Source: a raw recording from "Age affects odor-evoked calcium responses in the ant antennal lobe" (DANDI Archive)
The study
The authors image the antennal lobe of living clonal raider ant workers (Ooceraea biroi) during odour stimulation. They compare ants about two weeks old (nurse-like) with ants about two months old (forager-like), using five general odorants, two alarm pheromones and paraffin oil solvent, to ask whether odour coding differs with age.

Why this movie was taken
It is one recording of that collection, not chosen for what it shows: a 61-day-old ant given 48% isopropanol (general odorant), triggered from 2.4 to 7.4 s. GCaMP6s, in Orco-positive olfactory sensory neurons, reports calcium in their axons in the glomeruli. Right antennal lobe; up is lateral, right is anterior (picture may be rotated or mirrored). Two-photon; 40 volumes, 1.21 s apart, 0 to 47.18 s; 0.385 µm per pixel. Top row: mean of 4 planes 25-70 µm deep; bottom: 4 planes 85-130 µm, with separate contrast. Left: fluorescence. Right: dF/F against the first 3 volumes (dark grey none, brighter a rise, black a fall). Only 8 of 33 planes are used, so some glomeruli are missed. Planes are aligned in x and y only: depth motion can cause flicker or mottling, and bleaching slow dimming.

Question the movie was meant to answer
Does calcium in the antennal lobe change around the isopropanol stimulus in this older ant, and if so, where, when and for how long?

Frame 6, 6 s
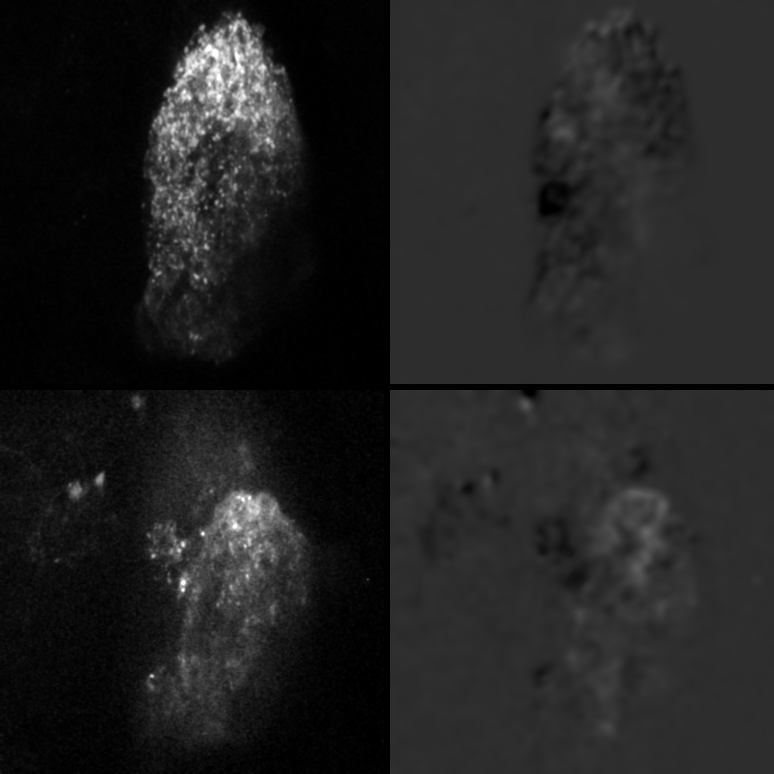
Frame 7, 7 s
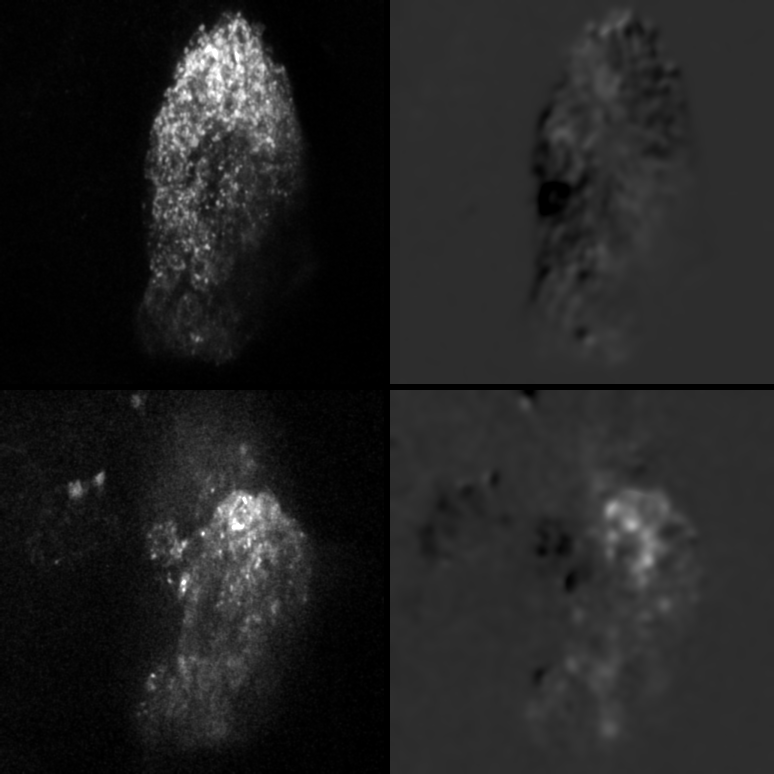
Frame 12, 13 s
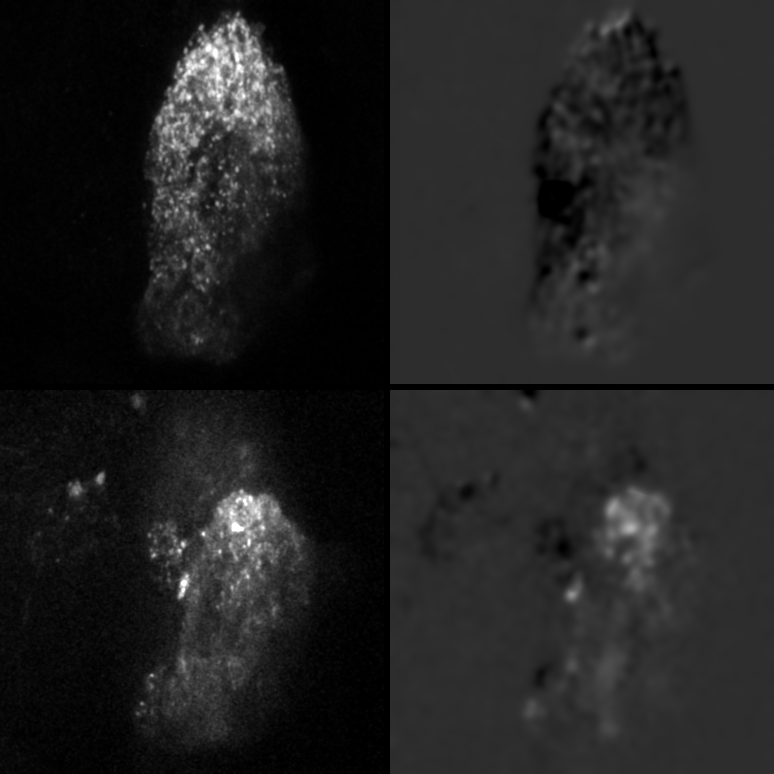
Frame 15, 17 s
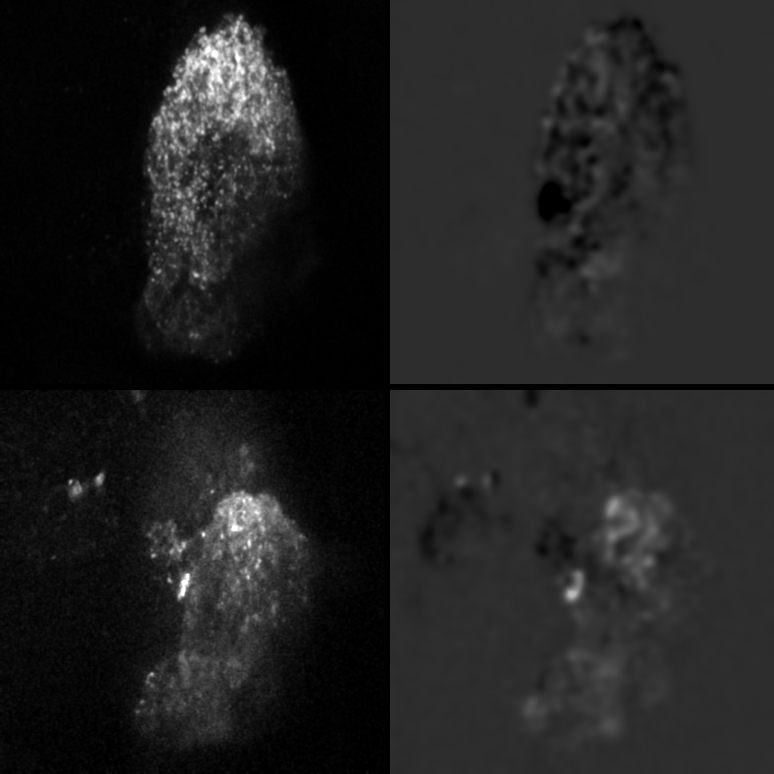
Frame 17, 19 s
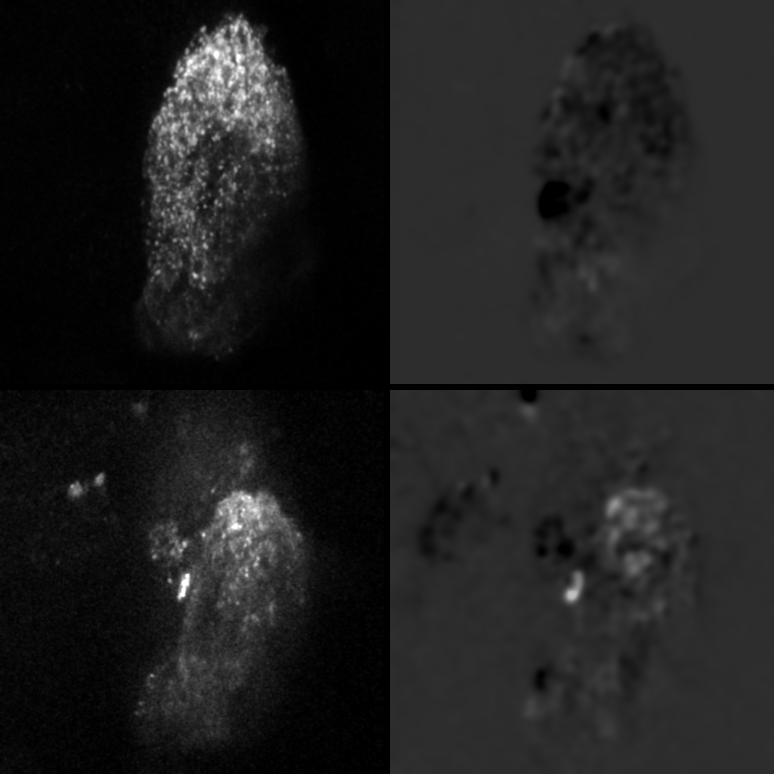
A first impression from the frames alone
One glomerulus-sized patch of sensory terminals loses about a third of its fluorescence around the trigger and never recovers. Seen: a faint dark outline appears in the patch at about 2-4 s, becomes a solid dark patch by 6-8 s, and stays to 47 s through all later mottling. My notes measured about a third below baseline even when puncta were back in their baseline positions (15-16 and 21 s), against about a tenth around it. Its edge is much sharper than bleaching of the whole field would give. Known: olfactory sensory neurons fire spontaneously, and odours can inhibit some receptors. Inference: either one glomerulus's ongoing activity ended, or the odour or air flow suppressed its tonic firing, or the patch bleached locally. The dimming starts before the cap's first rise and within the time uncertainty of the trigger, so the movie cannot choose between these. A lasting fall in presynaptic calcium in a single glomerulus would be unusual beside the excitatory responses usually reported.

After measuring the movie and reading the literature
One ant smell-map unit dims during recording
In one old clonal raider ant, a single spot about 14 µm wide in the brain's first smell centre loses about a third of its calcium-sensor light early in a recording and stays dim for its remaining 40 s, and the same spot dims again in a second trial of the same odour and more weakly in one of another odour, but no odour-free trial was available to show that the odour caused it.

Not testable here: a solvent or no-odour trial, a reference label, and the full 33-plane volume. The cause is therefore unproven, and everything below concerns one patch in one ant.

The dark patch itself is real. In the fluorescence panel a bounded unit about 14 µm wide at the posterior edge of the superficial lobe is bright in the first frames and dim by frame 8. It loses about a third, its surroundings about a tenth. Frames at matched focus still give -31 to -38%, and after depth regression its step is in the lowest 0.1% of same-sized patches. Averaging four planes may blur its size but cannot alone make it change over time; depth motion could, and in another ant it makes steps almost as large. Calling it a glomerulus is inference.

The fall occurs in 3 of 3 trials of this ant: clearly in both isopropanol trials and weakly in 3-hexanone, where a focus jump coincides. No place outside this glomerulus and its fringe shares a comparable fall in all three. Relative to the lobe the patch starts high and ends low each time, arguing against permanent bleaching. None of three other ants shows a comparable prompt fall; one has a slow posterior dimming of unknown identity.

Timing is the main weakness. Raw values fall from the first frame and fit decay from scan start best. Compared with the rest of the lobe, however, the pre-trigger fall is ordinary (6th to 12th percentile of patches) and the fall from frame 3 to 8 is exceptional (lowest 0.14%). With depth terms any onset up to 3.5 s fits, and onset differs between trials. I favour stimulus-linked suppression of a tonically active sensory glomerulus, at about even odds; decay of earlier or scan-triggered activity is the chief rival, then depth motion. "Never recovers" holds only to 47 s.

Suppression of sensory neurons is known: fly sensory glomeruli show it with GCaMP, and 12% of carpenter ant projection-neuron responses were decreases. The source paper mentions only very small negative deflections to propionic acid in young ants, and its baseline and maximum projections would tend to hide this fall. What remains new is its duration, in one animal; ten literature searches found no match.

Decisive next step: all planes, all 21 odour trials and the solvent trial of this ant.

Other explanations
(1) Decay of activity already high at scan start (earlier stimulus, spontaneous event, or a laser/scan-start effect): about 25%. For: raw fall from frame 1, tau about 4 s, best start 0-0.6 s, and highest starting core/lobe ratio of the three trials. Against: relative to the lobe the pre-trigger fall is not unusual and the other two trials fall mostly after the trigger. (2) Depth motion: about 15%. For: motion occurs in every trial; in 16047133 it makes steps of similar raw size; most planes unseen. Against: matched-focus loss, plateau stable through focus flips, depth-regressed step in the lowest 0.1% in both isopropanol trials and at the same spot, no deeper gain. (3) Local photobleaching: about 8%. For: no recovery inside any movie, brighter pixels lose more. Against: equally bright neighbours lose far less, and the start of every trial is high again relative to the lobe; trial order and laser settings unknown. (4) Display, dF/F or averaging artefact: about 2%; present in the fluorescence panel. The mean of 4 planes can mix glomeruli at different depths and dilute or distort the size, but does not itself create a time change.

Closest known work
Nearest: PMC5676773 (opened): odours inhibit basal firing of Drosophila sensory neurons, confirmed as inhibition of GCaMP6m signal in their glomeruli. Same: sign, cell type, kind of sensor. Differs: species, identified receptors; passages read do not report a fall lasting about 40 s. PMC2841603 (opened): carpenter ant antennal lobe, 12% of odour responses were calcium decreases, slower than excitation. Same: ant, glomerular scale, decrease. Differs: projection neurons, ratiometric dye, 1 s odours. PMC11265976 (opened): very small negative propionic acid deflections in young ants; same preparation, different odour, age, size. PMC13733831 (opened, abstract-length text only): spontaneous calcium events in pupal clonal raider ant sensory neurons; not adults. PMC6581506 and PMC3499765 (seen in searches, not opened). What is left as new: only the long duration in one ant sensory glomerulus, seen in one animal.

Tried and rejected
Focus matching and depth regression as full explanations: loss remains in the main movie and second isopropanol trial. Gain in the deeper panel: none in the main movie. My first reading that the patch specifically declines before the trigger: weakened, since relative to the lobe the pre-trigger fall is ordinary among patches. Onset fits with depth terms: cannot separate scan start from trigger in the main movie. Other ants: no compact persistent drop in 16041160 or 16049146; those in 16047133 flicker as motion does. The 16041160 posterior patch falls slowly to about -30% near 26 s and is -16% at matched focus; it is that movie's largest relative step, at a similar posterior position, but its identity is unknown and it is not counted. Map agreement of the two isopropanol trials is not specific: 0.62 even without the patch; agreement with 3-hexanone is weak (0.20 and 0.30, or -0.07 and 0.17 without it). First call-34 run failed for 3-hexanone steps (edge values) and stopped early; repeated correctly in a check.

